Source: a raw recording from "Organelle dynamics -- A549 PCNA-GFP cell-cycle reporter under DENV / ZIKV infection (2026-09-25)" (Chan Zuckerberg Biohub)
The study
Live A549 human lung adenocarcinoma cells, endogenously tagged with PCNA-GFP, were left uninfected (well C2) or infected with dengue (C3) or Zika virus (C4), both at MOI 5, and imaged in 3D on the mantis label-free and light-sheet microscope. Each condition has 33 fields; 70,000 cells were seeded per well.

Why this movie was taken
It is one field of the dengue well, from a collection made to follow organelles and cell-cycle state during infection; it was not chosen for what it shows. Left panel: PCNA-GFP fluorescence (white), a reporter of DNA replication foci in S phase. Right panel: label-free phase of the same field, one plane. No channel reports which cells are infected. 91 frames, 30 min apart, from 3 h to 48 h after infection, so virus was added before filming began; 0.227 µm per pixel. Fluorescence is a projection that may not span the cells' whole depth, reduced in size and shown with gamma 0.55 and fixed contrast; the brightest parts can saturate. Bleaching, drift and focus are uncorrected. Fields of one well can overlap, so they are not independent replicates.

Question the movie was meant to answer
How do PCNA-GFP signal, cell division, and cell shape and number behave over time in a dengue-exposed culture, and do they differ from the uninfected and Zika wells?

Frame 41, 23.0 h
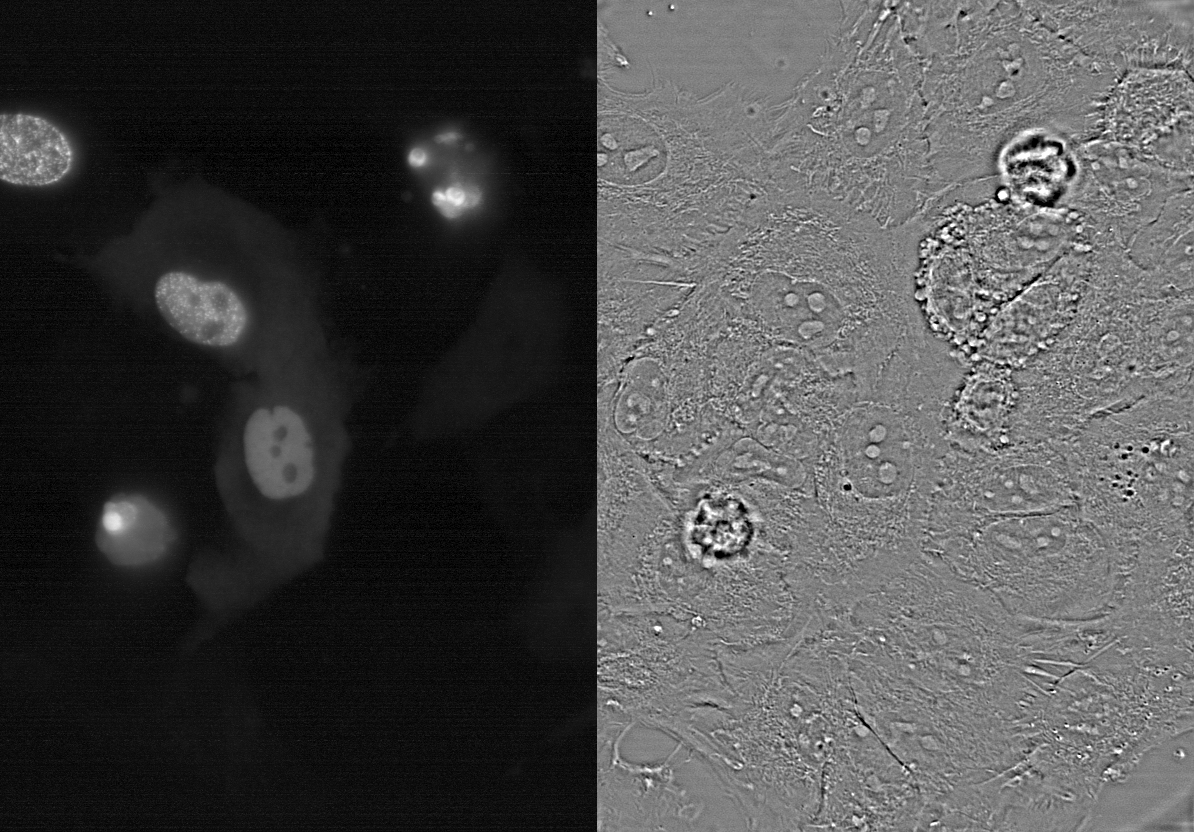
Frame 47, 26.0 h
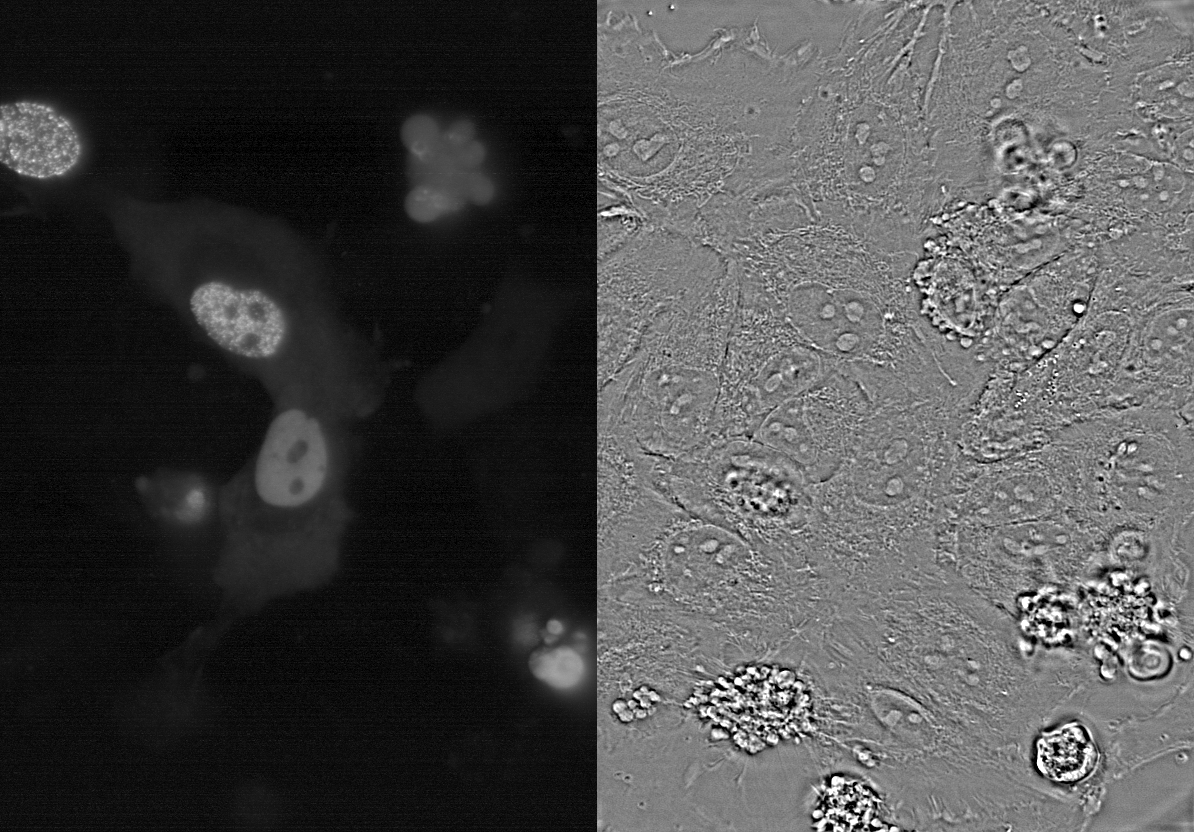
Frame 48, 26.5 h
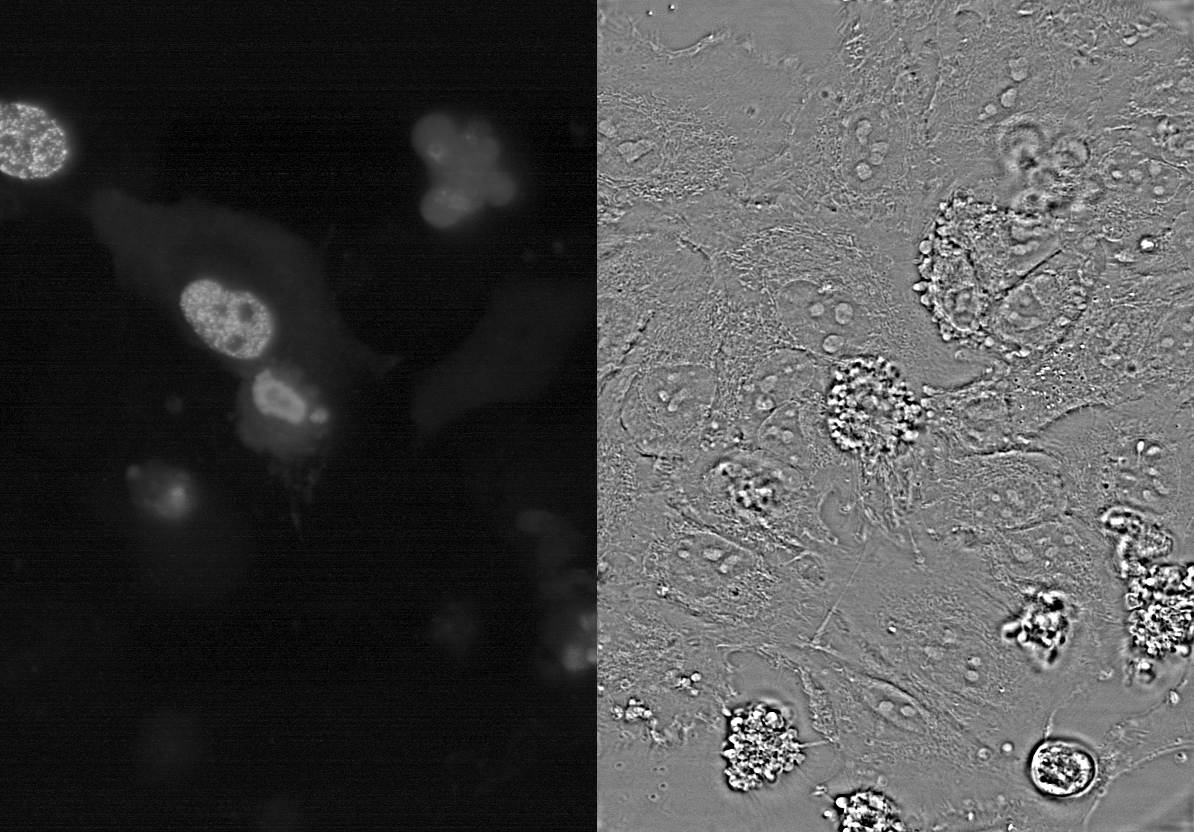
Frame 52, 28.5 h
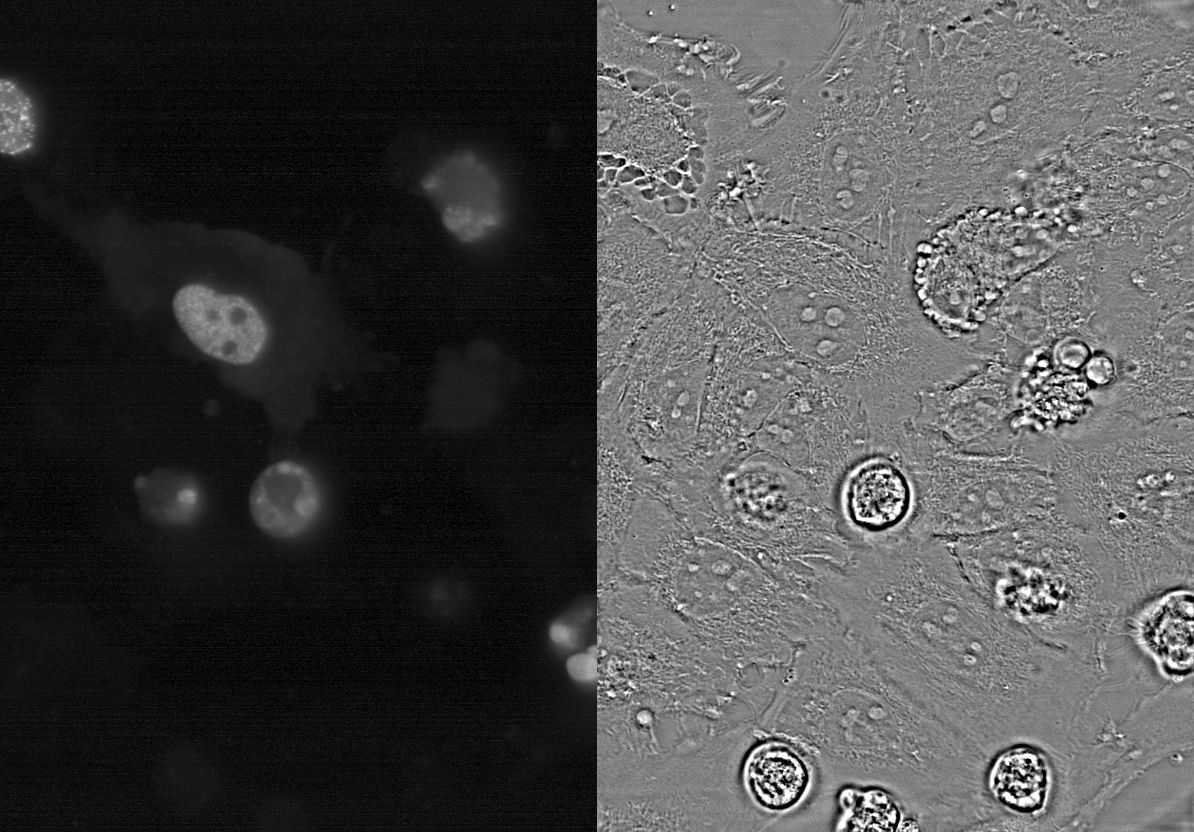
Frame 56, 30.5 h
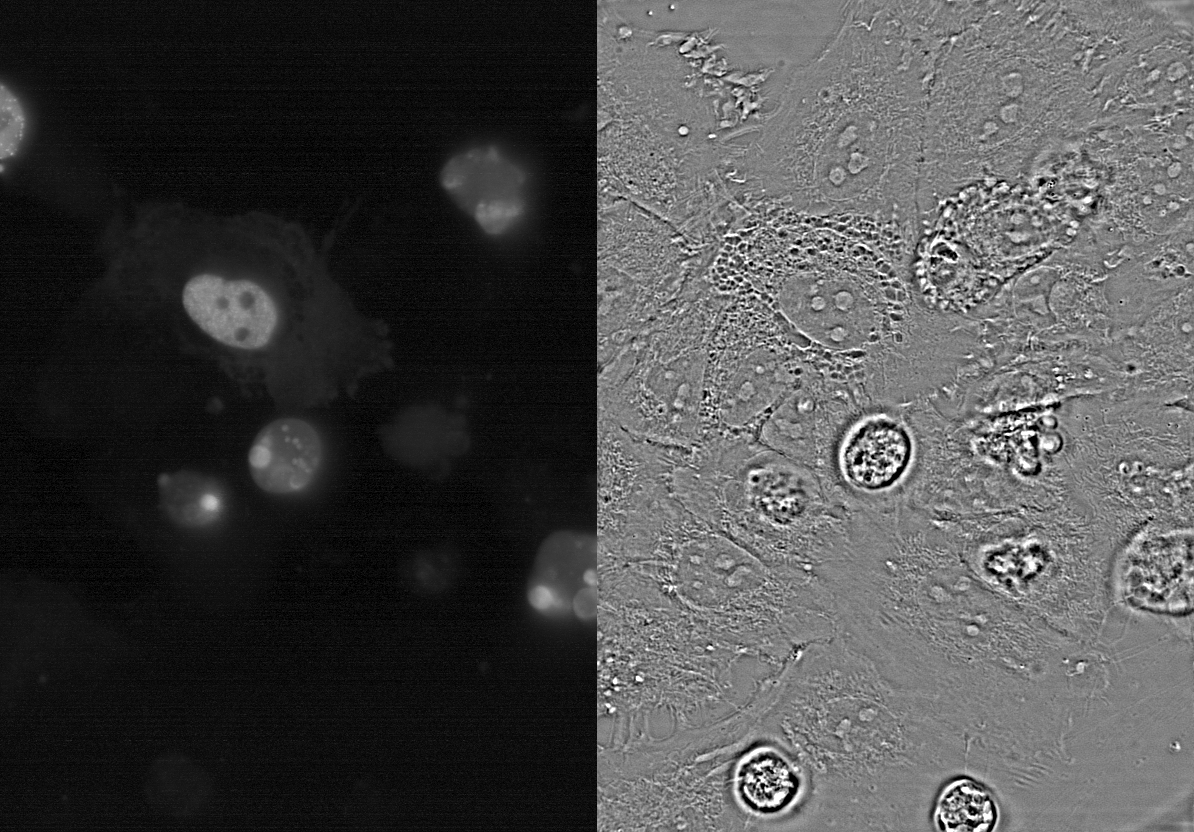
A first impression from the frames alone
S-phase foci fade after about 6 h without a recognisable late-S pattern, and no mitosis follows. Seen: foci appear at 22.5-23.0 h, coarsen to about 26 h, fade to mottling by 28.5-29 h and to near smoothness by 40 h, with no sparse rim foci like those of the earlier cell at 13.5-15.5 h. She remains undivided at 46.0 h. The notes' uninfected daughters kept foci for about 15 h and divided 17.5-19 h after onset. Inference: premature collapse or stalling of the replication programme, possibly followed by arrest with incompletely replicated DNA.

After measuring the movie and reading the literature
DNA copying sites fade midway in virus-exposed cells
In 4 clearly followed virus-exposed lung cells (3 dengue wells' cells, 1 Zika) that began copying their DNA 17-23 hours after virus was added, the bright copying sites faded without the usual late pattern and none was seen to divide, whereas all 6 uninfected cells followed to the end of copying showed that late pattern.

Untested: infection of the cells, DNA synthesis, DNA content and damage. No channel reports them. Cells were chosen by eye, not scored blind or exhaustively.

PCNA foci normally change in order: many fine foci, then fewer bright ones, then a smooth G2 nucleus and mitosis. All 6 uninfected nuclei tracked to the end of S showed a terminal rise in focus contrast to 0.249-0.352, then a drop to about 0.05; where onset was secure (4), foci lasted 13.5-15 h.

The surviving daughter in the dengue field did not. Her foci appeared at 23.0 h, peaked at 23.5 h (0.202) and fell to 0.093 by 29 h and 0.070 by 46 h, with no late pattern and no mitosis; she contracted at 46.5 h. Her edge was no less sharp after fading than before foci, and a neighbour showed late foci at the same times. The projection could still miss foci outside its depth, and in the repeats focus was judged only by eye.

Similar cells exist. Of 11 virus-well nuclei examined, 4 fade clearly (3 dengue, 1 Zika), 1 probably, 1 is intermediate and 5 show late foci. None of the 4 was seen to divide, but one died about 16 h after onset. All 5 tracked nuclei starting at 17 h or later fade, counting the less clear one; one early starter finished and one was intermediate. Two uninfected sisters starting at 27.5-28 h finished and divided. The dependence on time of entry is suggestive only: a dengue-well nucleus that entered before 18 h still had late foci at 31 h.

Several measurements go against a stalled programme. Separation from controls is complete at 10 h, a mark chosen afterwards, and overlaps at 6-8 h in two fading cells. The three other clear cells grew in area and PCNA much like uninfected ones, and the Zika cell may simply have finished with a weak late pattern. Vacuoles marked 2 of 4, arose near 30 h in dengue and Zika fields alike, and regressed in one.

So the observation is confirmed for the main cell, with the correction that contrast falls from 23.5 h. Premature loss of foci is the best reading of that cell; arrest with incomplete DNA, and any viral mechanism, are inference. Host translation repression by dengue in A549 is the nearest paper I opened. Eight searches found no PCNA-based report of flaviviruses interrupting S phase; this is a limited search. EdU with viral antigen staining, DNA content, gammaH2AX, z-stacks and all 99 fields scored by S-entry time would decide it.

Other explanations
1. Focus or projection hides late foci. For: projection may not span the depth; z-stacks not seen; edge sharpness measured only in the main cell. Against: nucleoli resolved, same-field neighbour shows late foci. 0.08 for the main cell, 0.15 for the repeats.
2. Bleaching or noise. Contrast is normalised; late-starting uninfected nuclei keep foci. 0.03.
3. S phase finished with a weak or missed late pattern. Against in the main cell: contrast fell below 0.1 by 5.5-6 h, against 13.5-15 h of foci in the four best uninfected tracks. Plausible for Zika top and DENV 0353 right. 0.1 main, 0.25 repeats.
4. DNA damage or intra-S checkpoint as mechanism: untested, 0.3.
5. General stress, interferon or pre-death decline without infection of that cell: untested, 0.3. The main cell lived about 17 h after fading.
6. Defect of this one lineage, or a well effect. Sister died at 26.5 h without foci. Similar cells elsewhere argue against a lineage defect; one well per condition leaves a well effect possible. 0.15.

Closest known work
Nearest opened: PMC5225315 (passages): DENV represses host translation in Huh7 and A549, progressively over 48 h in Huh7. Same virus and cell line; no PCNA or S-phase tracking in the passages read. Left as new: gradual loss of replication foci mid-S in single flavivirus-exposed cells.
PMC9093132 (passages): Zika in neural progenitors causes DNA damage without Chk1/Chk2 activation and unscheduled mitotic entry. Different cells, opposite fate.
PMC12197577 (opened by word search, no match for PCNA, cell cycle or S phase): live imaging of Flaviviridae.
Not opened, abstracts only: PMC11765805 (hydroxyurea removes PCNA as DNA synthesis drops); PMC9937006 (coronavirus S and G2/M arrest); PMC10653888 (eIF2a phosphorylation peaks at 24 h with DENV and ZIKV, translation arrest only with DENV4). The last weakens a shared translation shut-off explanation for Zika.

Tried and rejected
Stalling and restart: DENV 0002 and DENV 0353 middle lose and partly regain foci; I withdraw this as evidence because focus was not measured there.
PCNA shortage as a general cause: main cell dims, the other three clear cells do not.
Nuclear growth as a proxy for DNA copied: uninfected tracks range from about +2% to +61%, so it does not discriminate, but it gives no support for incomplete copying in the repeats.
Edge sharpness during foci is inflated by the foci, so only before/after was compared.
Tracks discarded or downgraded: 'main_left_sib' (wrong object); C2_0011 uA/uB (merged); early parts of C2_0138 top and mid and of Zika middle (unstable segmentation, onset not used; the 16.5 h duration in my first version is dropped); late contrast rises in DENV 0002 and Zika low (dying cells).

